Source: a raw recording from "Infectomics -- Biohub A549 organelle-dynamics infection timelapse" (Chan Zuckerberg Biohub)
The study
Live A549 human lung adenocarcinoma cells carrying a fluorescent organelle reporter are filmed over time on Mantis, a label-free and light-sheet microscope, uninfected or infected with Zika or dengue virus (MOI 5). The collection records organelle behaviour during infection.

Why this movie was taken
It is one uninfected control field (no virus or vehicle), well B4, among 12 control fields in wells B1 and B4; fields of one well may overlap. Top: fluorescence, green = G3BP1 (cytosolic; gathers in stress granules), magenta = mCherry viral infection sensor. From general knowledge, not the record, such sensors are anchored in the endoplasmic reticulum and move into the nucleus when cut by the viral protease. Bottom: label-free phase of the same field, one plane. 22 frames, 27.8 min apart, 5 to 14.73 h after the plate's other wells were infected (taking the archive's time as the first frame); 0.190 µm per pixel. Fluorescence is a projection that may not span the cells' whole depth, with gamma 0.7 and fixed contrast; bright parts can saturate. Bleaching, drift and focus are uncorrected. The field was not chosen for any event.

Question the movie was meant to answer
Without virus, how are G3BP1 and the sensor distributed, and do they or the cells change over these hours?

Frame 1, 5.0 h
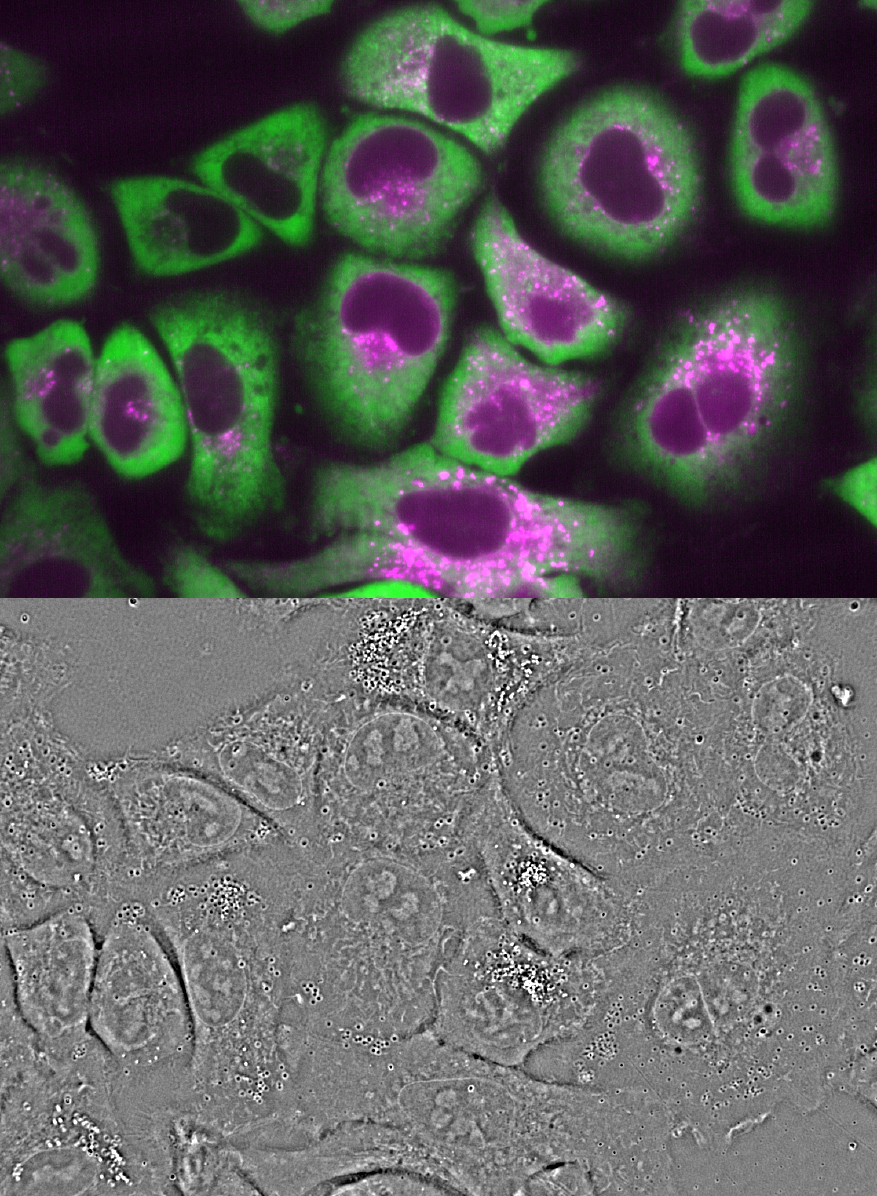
These A549 lung epithelial cells are unstressed and spread in a loose, subconfluent sheet. G3BP1, an RNA-binding protein, normally stays dispersed in the cytosol. When translation initiation stalls, mRNAs released from polysomes let it condense into stress granules (PMC10824102), a response that flaviviruses are known to suppress or divert (PMC6613768). Here G3BP1 fills the cytoplasm smoothly, is excluded from nuclei and forms no clear granules, so translation is probably not broadly arrested. Its level differs from cell to cell.

The mCherry sensor should sit on ER membranes until a viral protease frees its reporter to enter the nucleus. A faint part of it does look ER-bound, as a thin rim on the nuclear envelope of many cells and a cytoplasmic haze. Nuclei carry a dim, even signal, typically about 0.6 of the surrounding cytoplasm, which could be a little unanchored sensor or out-of-focus light, and sets the baseline. The brightest sensor lies in puncta beside the nucleus, often in a nuclear indentation. These may be lysosomes or Golgi-area compartments holding acid-resistant mCherry (PMC3931630), or aggregates of overexpressed sensor; no marker distinguishes them. Cells differ greatly in this load.

Phase, from refractive index, shows intact nuclei with prominent nucleoli, threadlike probable mitochondria, and clusters of dense droplets or vesicles in some cells. One spread cell has two closely apposed nuclei, and another near the field edge has two touching nuclei or one pinched in two. The coming hours test whether this baseline holds without infection.

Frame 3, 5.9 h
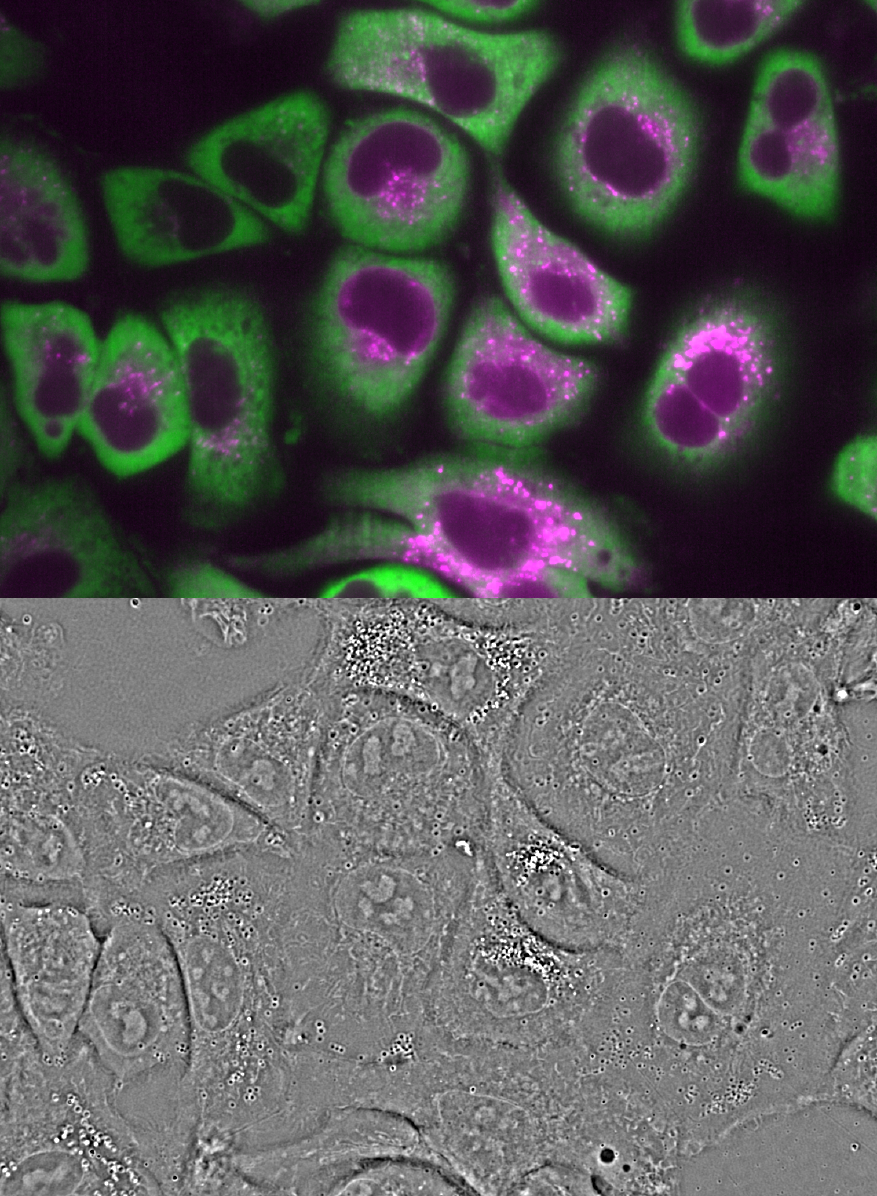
The uninfected cells keep remodelling their shape and endomembranes without a stress response: G3BP1 stays diffuse in almost every cell, and no nucleus shows a clear gain of sensor. The exception is one tiny G3BP1 focus beside the nucleus of the most droplet-filled cell, clear from 5.5 h. It has no matching sensor punctum, and a single focus is not a stress granule response; it may be a small aggregate or a condensate at the centrosome.

In the cell with two apposed nuclei, sensor puncta draw in modestly over both steps and pack as a cap around one nucleus. Its thick, G3BP1-rich centre narrows by about a quarter, but G3BP1 outlines shrink by about a sixth across the rest of the field too, so part of this is probably a shift in fluorescence plane. Inward transport, probably by dynein on microtubules, could bring the puncta in, but contraction of the cell body could carry them passively. Their mobility favours vesicular organelles over fixed aggregates, without proving it.

A thin line of sensor runs between that cell's two nuclei, as expected for sensor on ER or nuclear-envelope membrane.

Nearby, the tapered cell draws out its tail while the cell below withdraws a protrusion, as ordinary motility would produce. By 5.9 h the large spread cell below them has a round vacuole that excludes G3BP1 and looks optically thin in phase, perhaps a macropinosome.

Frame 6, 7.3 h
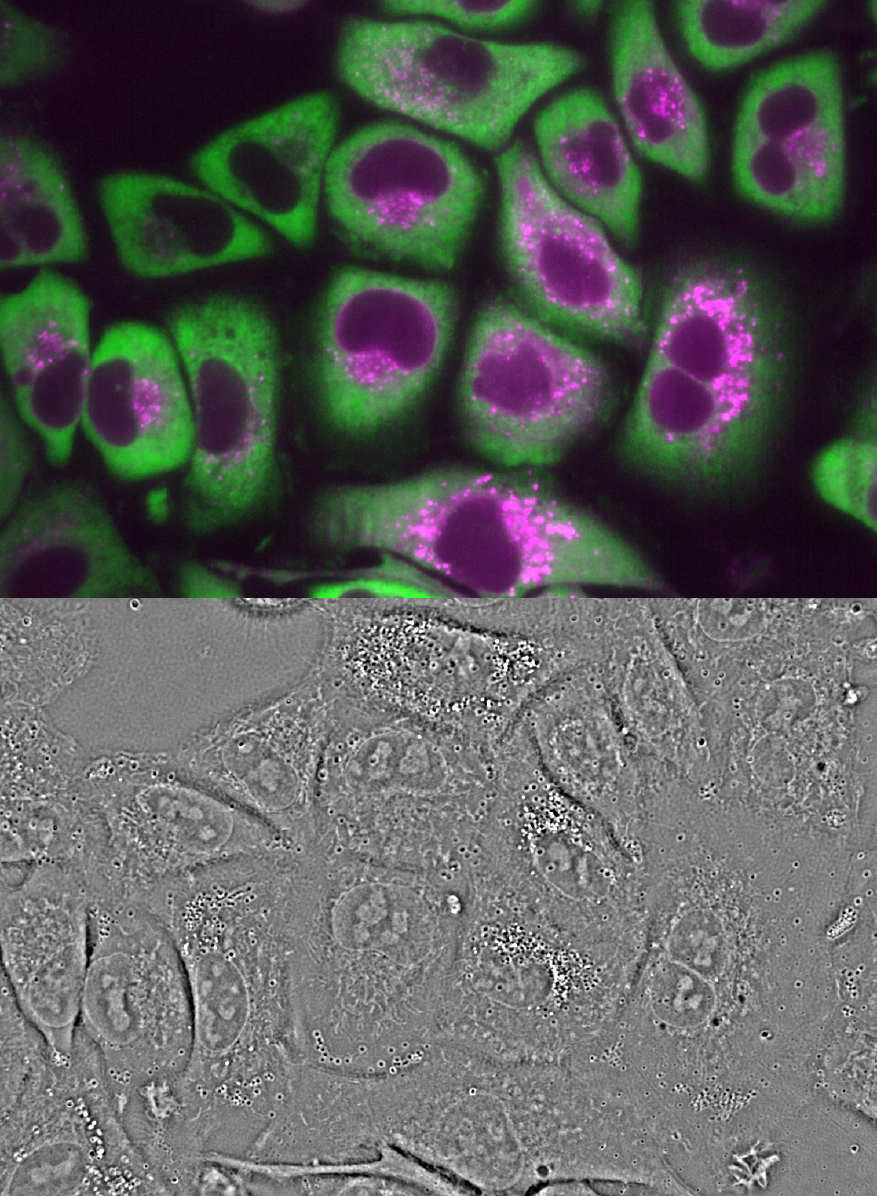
One uninfected cell completes mitosis, so this culture is still cycling. The broad, flat cell beside the tapered cell has an intact nuclear outline at 5.9 h. By 6.4 h it has rounded up, held by radial retraction fibres, and G3BP1 fills most of its former nuclear space, implying nuclear envelope breakdown; a dim central patch is probably chromosomes. Faint sensor now forms curved, concentric strands that skirt this patch, as mitotic ER does, so part of the sensor is membrane-bound. At 6.9 h a furrow divides the cell while G3BP1-containing blebs and protrusions cover the cortex, probably from actomyosin contraction. By 7.3 h two smaller daughters have spread, with nuclei again excluding G3BP1.

Each daughter inherits sensor puncta. Nuclear sensor is modestly above the mother's at 5.9 h, about 1.3-fold in one daughter and 1.7-fold in the other, whose puncta lie over the nucleus. It stays below the cytoplasmic level, so light from overlying sensor or a thicker cell could explain it better than protease release. Neither daughter forms clear G3BP1 granules.

In the binucleate cell, puncta redistribute along one side of both nuclei while the G3BP1-rich body widens again, so the earlier gathering was reversible. The large cell's vacuole moves inward and appears smaller, consistent with a maturing macropinosome.

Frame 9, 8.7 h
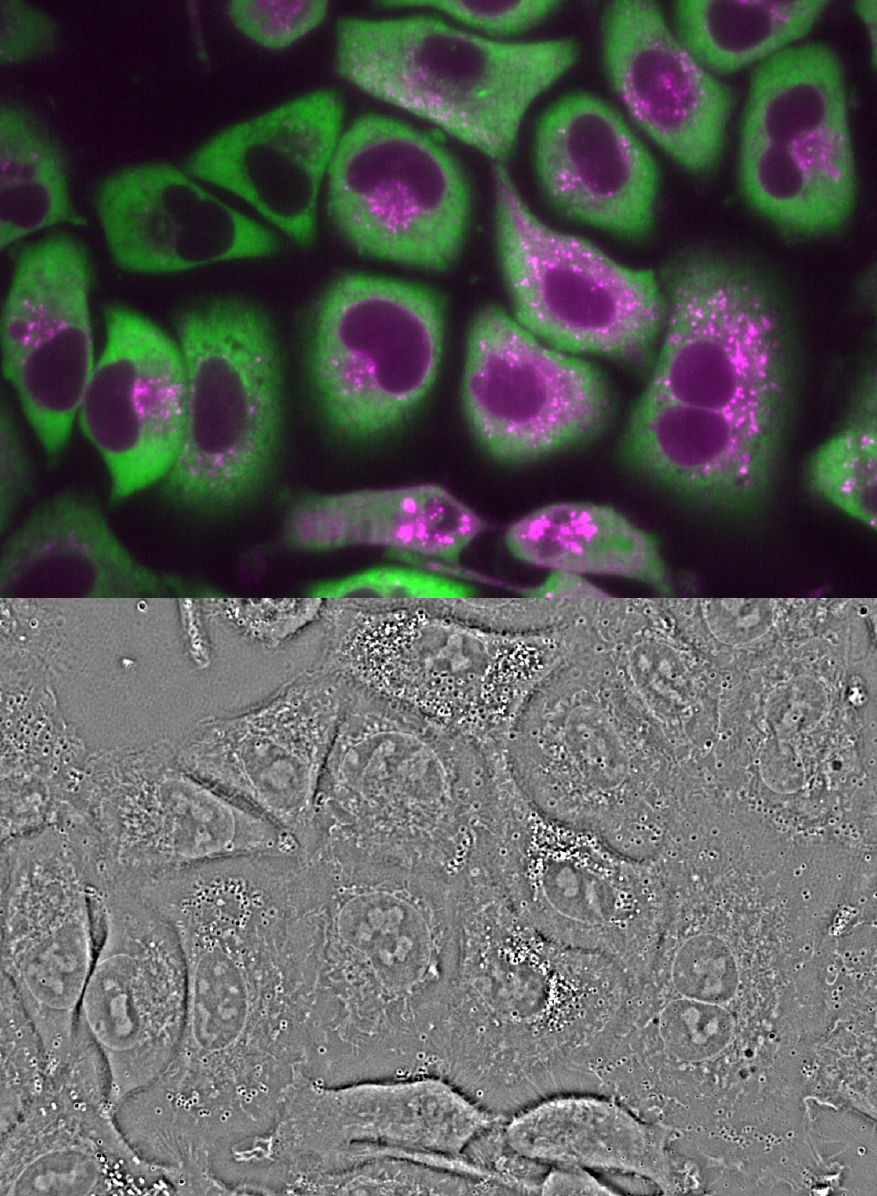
The large spread cell, the one with the earlier vacuole, now divides, a second mitosis in this uninfected field. Its nucleus is intact at 7.8 h. By 8.2 h the cell has contracted into a thick spindle shape with trailing arms and retraction fibres, and its nuclear outline is gone. A narrow band across its middle, low in both G3BP1 and sensor, is probably the metaphase plate, with chromosomes crowding out cytoplasm. By 8.7 h two daughters lie along the mother's long axis, joined by a thin bridge, so abscission is probably still pending.

Sensor puncta sit on both sides of the plate and both daughters inherit them, now clumped around small, irregular spaces that are probably re-forming nuclei. Neither shows clear nuclear sensor gain, and G3BP1 stays diffuse, again arguing against a false protease signal or mitotic stress granules.

The earlier division's daughters spread further. In the binucleate cell, packed puncta loosen and disperse, supporting mobile organelles over fixed aggregates.

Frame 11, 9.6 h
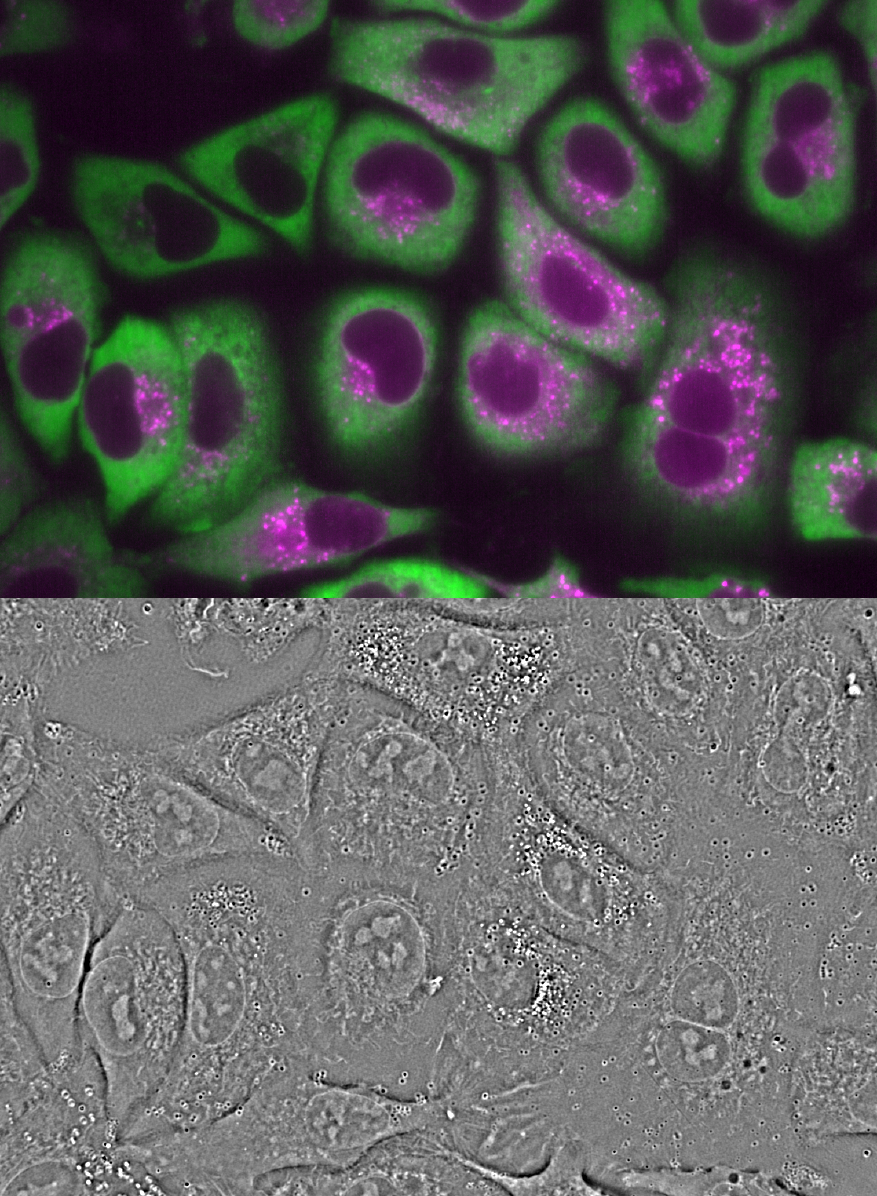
The newer daughters have left mitosis and are rebuilding interphase organisation. Between 8.7 and 9.2 h the daughter that stays in view forms a smooth oval nucleus that excludes G3BP1, confirming that the nuclear envelope has closed and nuclear import has resumed; by 9.6 h phase shows nucleoli within it. Its large sensor clumps resolve into smaller puncta packed on the side away from its sister, probably as organelles regather around the centrosome. Its nuclear sensor is about the mother's level at 9.2 h and lower by 9.6 h.

The sister moves rapidly away, roughly 35 µm by 9.2 h if it is the farther of two punctate cells now at the edge of the field, leaving thin fibres on the substrate. The nearer one was already beside it at 8.7 h. No bridge is visible, so abscission has probably occurred, though a fine bridge could be missed.

In the binucleate cell, puncta now reach further around the nuclei. The single tiny G3BP1 focus in the most droplet-filled cell, beside the first division's daughters, still sits next to the nucleus. Its persistence without multiplying argues against a developing stress granule response.

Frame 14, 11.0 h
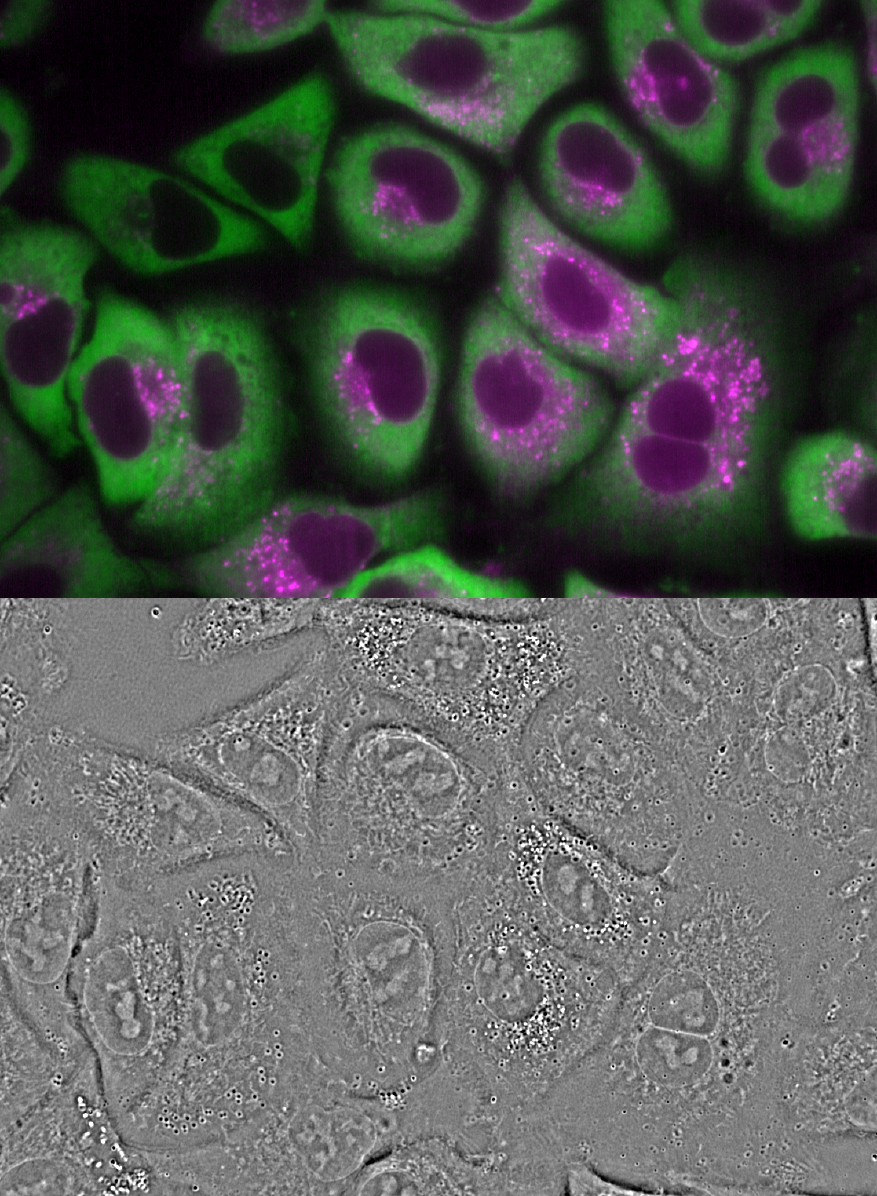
The remaining daughter of the later division keeps spreading into interphase shape. Its narrow tail shortens into a broad, thin edge and its nucleus goes from a compact oval to a wider, notched outline. Spreading probably flattens the nucleus through cytoskeletal compression, although post-mitotic nuclear growth may add to this. Its packed sensor puncta loosen beside the nucleus, while nuclear signal stays near that of its neighbours. Its probable sister, the farther punctate cell at the field edge, has left view by 10.1 h.

In the binucleate cell, puncta shift again, thinning along one flank and crowding on the other side of both nuclei. This repeated redistribution supports motile organelles, without identifying them. Sensor still outlines the boundary between the two nuclei.

One daughter of the first division shows a bright punctum over its nucleus, but its nucleus-wide sensor, raised just after mitosis, has fallen back close to the mother's level. This is more consistent with an organelle in a fold or above the nucleus than with released reporter. The tiny G3BP1 focus in the most droplet-filled cell remains beside the nucleus, fainter at 11.0 h, and G3BP1 otherwise stays diffuse.

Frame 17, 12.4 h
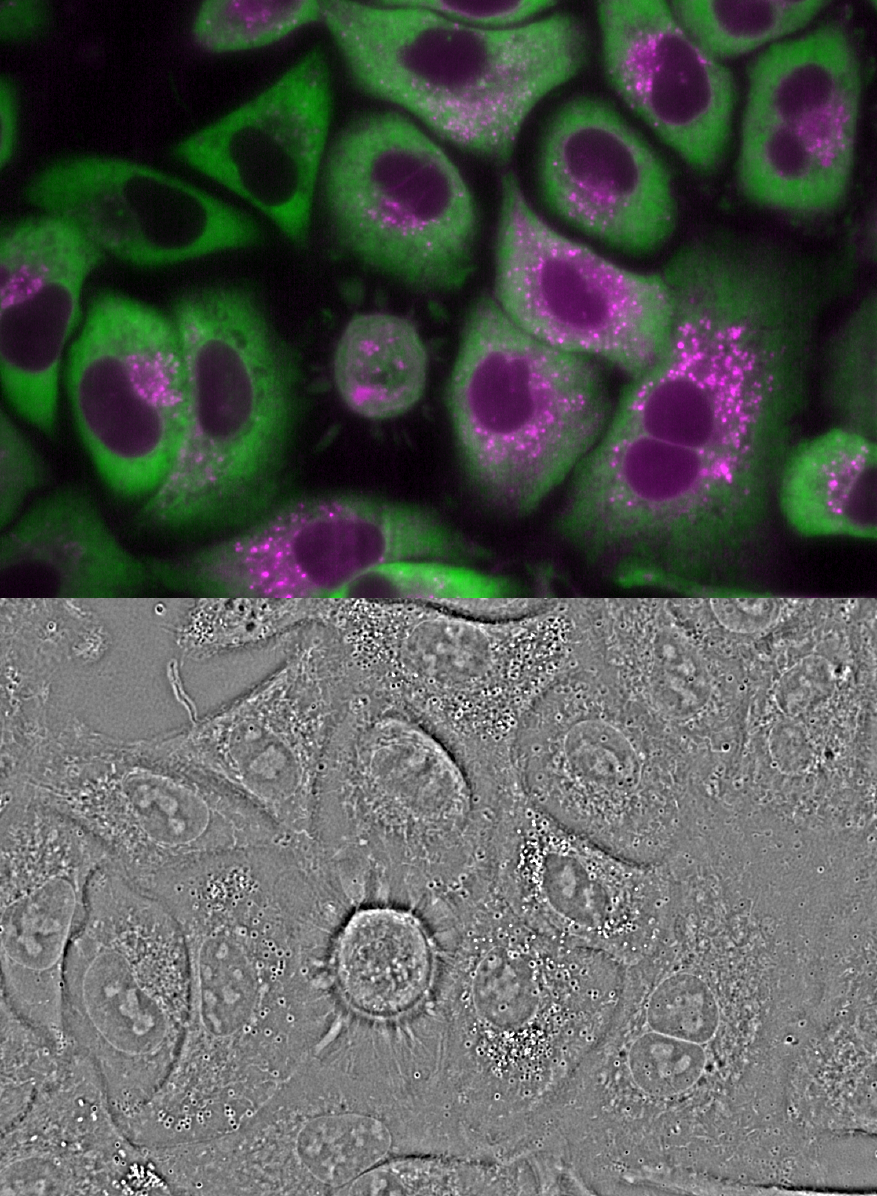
A third cell enters mitosis in this uninfected field, and this time its prophase is visible. The cell between the side-by-side pair and a neighbour with clustered droplets begins with a notched nucleus, prominent nucleoli and sensor puncta packed on one side. By 11.9 h its nucleus is rounder and granular in phase with the nucleoli gone, as expected when chromosomes condense, yet it still excludes G3BP1, so the envelope is still a barrier. The puncta now spread around the nucleus, probably as perinuclear organelles disperse or follow separating centrosomes. By 12.4 h the cell is a sphere on retraction fibres and G3BP1 enters the former nuclear space, showing envelope breakdown. No plate is evident. G3BP1-containing blebs surround this sphere, as they did the first dividing cell when it was furrowing but not when newly rounded, so its stage could lie anywhere from prometaphase to anaphase seen end-on. Its dimmer G3BP1 may reflect height outside the projection rather than loss.

The cell above extends slightly toward the vacated space, and faint sensor lines across its nucleus are probably envelope folds. The lone G3BP1 focus persists in the most droplet-filled cell; elsewhere G3BP1 stays diffuse and nuclear sensor near baseline.

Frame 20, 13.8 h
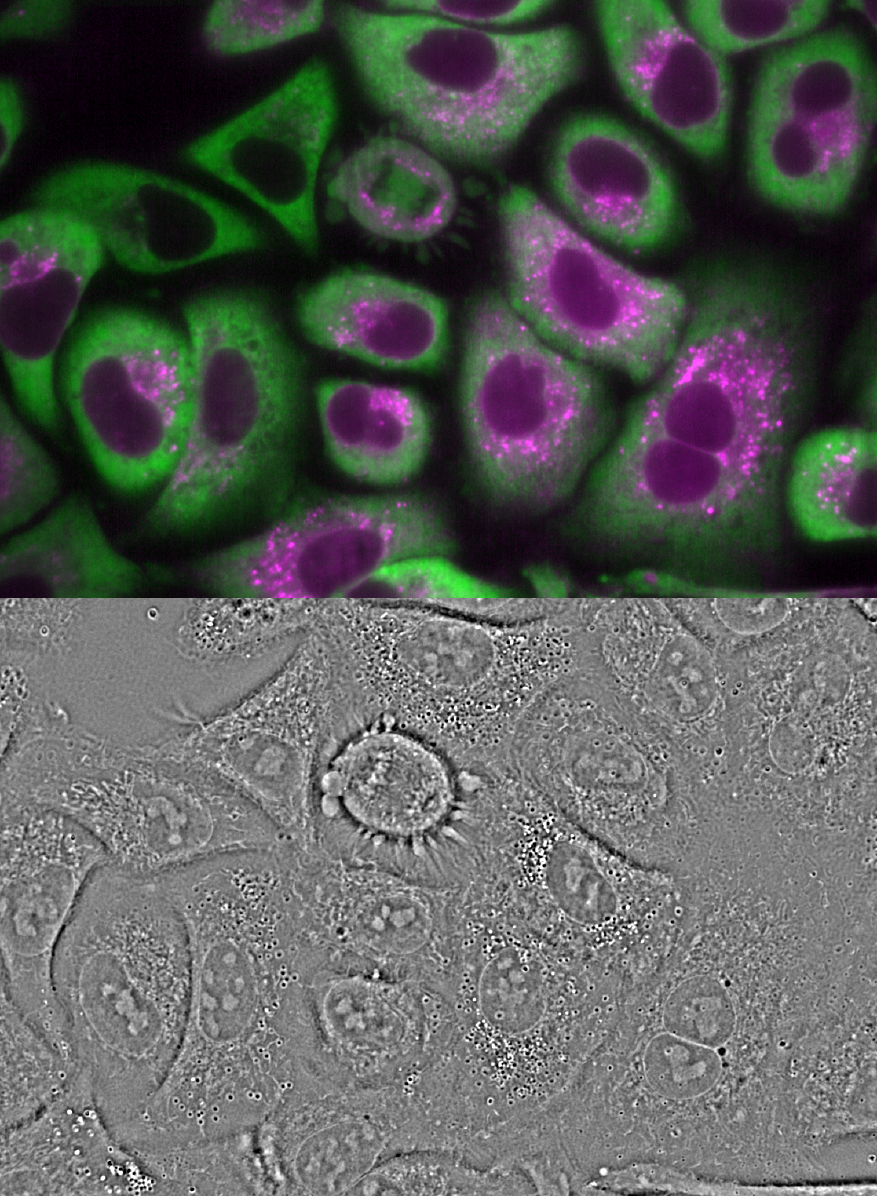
The third division finishes quickly, and the cell just above begins a fourth. The rounded cell has split by 12.9 h, less than 28 min after it was a single sphere. Its daughters carry protrusions and already have small zones that exclude G3BP1. By 13.3 h these zones are larger and phase begins to show nucleoli, which are plain by 13.8 h, so envelopes have closed and nuclei have probably grown by import. The lower daughter's nucleus appears bilobed around its packed sensor puncta, perhaps moulded by organelles gathered at the centrosome. Nuclear sensor is about 1.4 times the mother's at prophase but holds steady, without the progressive rise that protease release should give.

In the cell above, the nuclear folds smooth out by 12.9 h, and phase suggests condensing chromatin, consistent with prophase. It is a sphere by 13.3 h. By 13.8 h it is in anaphase: two parallel bars that exclude G3BP1, about 9 µm apart and matched by granular bands in phase, are the separating chromosome sets. Its cortex blebs, G3BP1 fills the space between the bars, and the sensor is kept out of this whole central region, as membranes usually are from the spindle. Its G3BP1 remains diffuse.

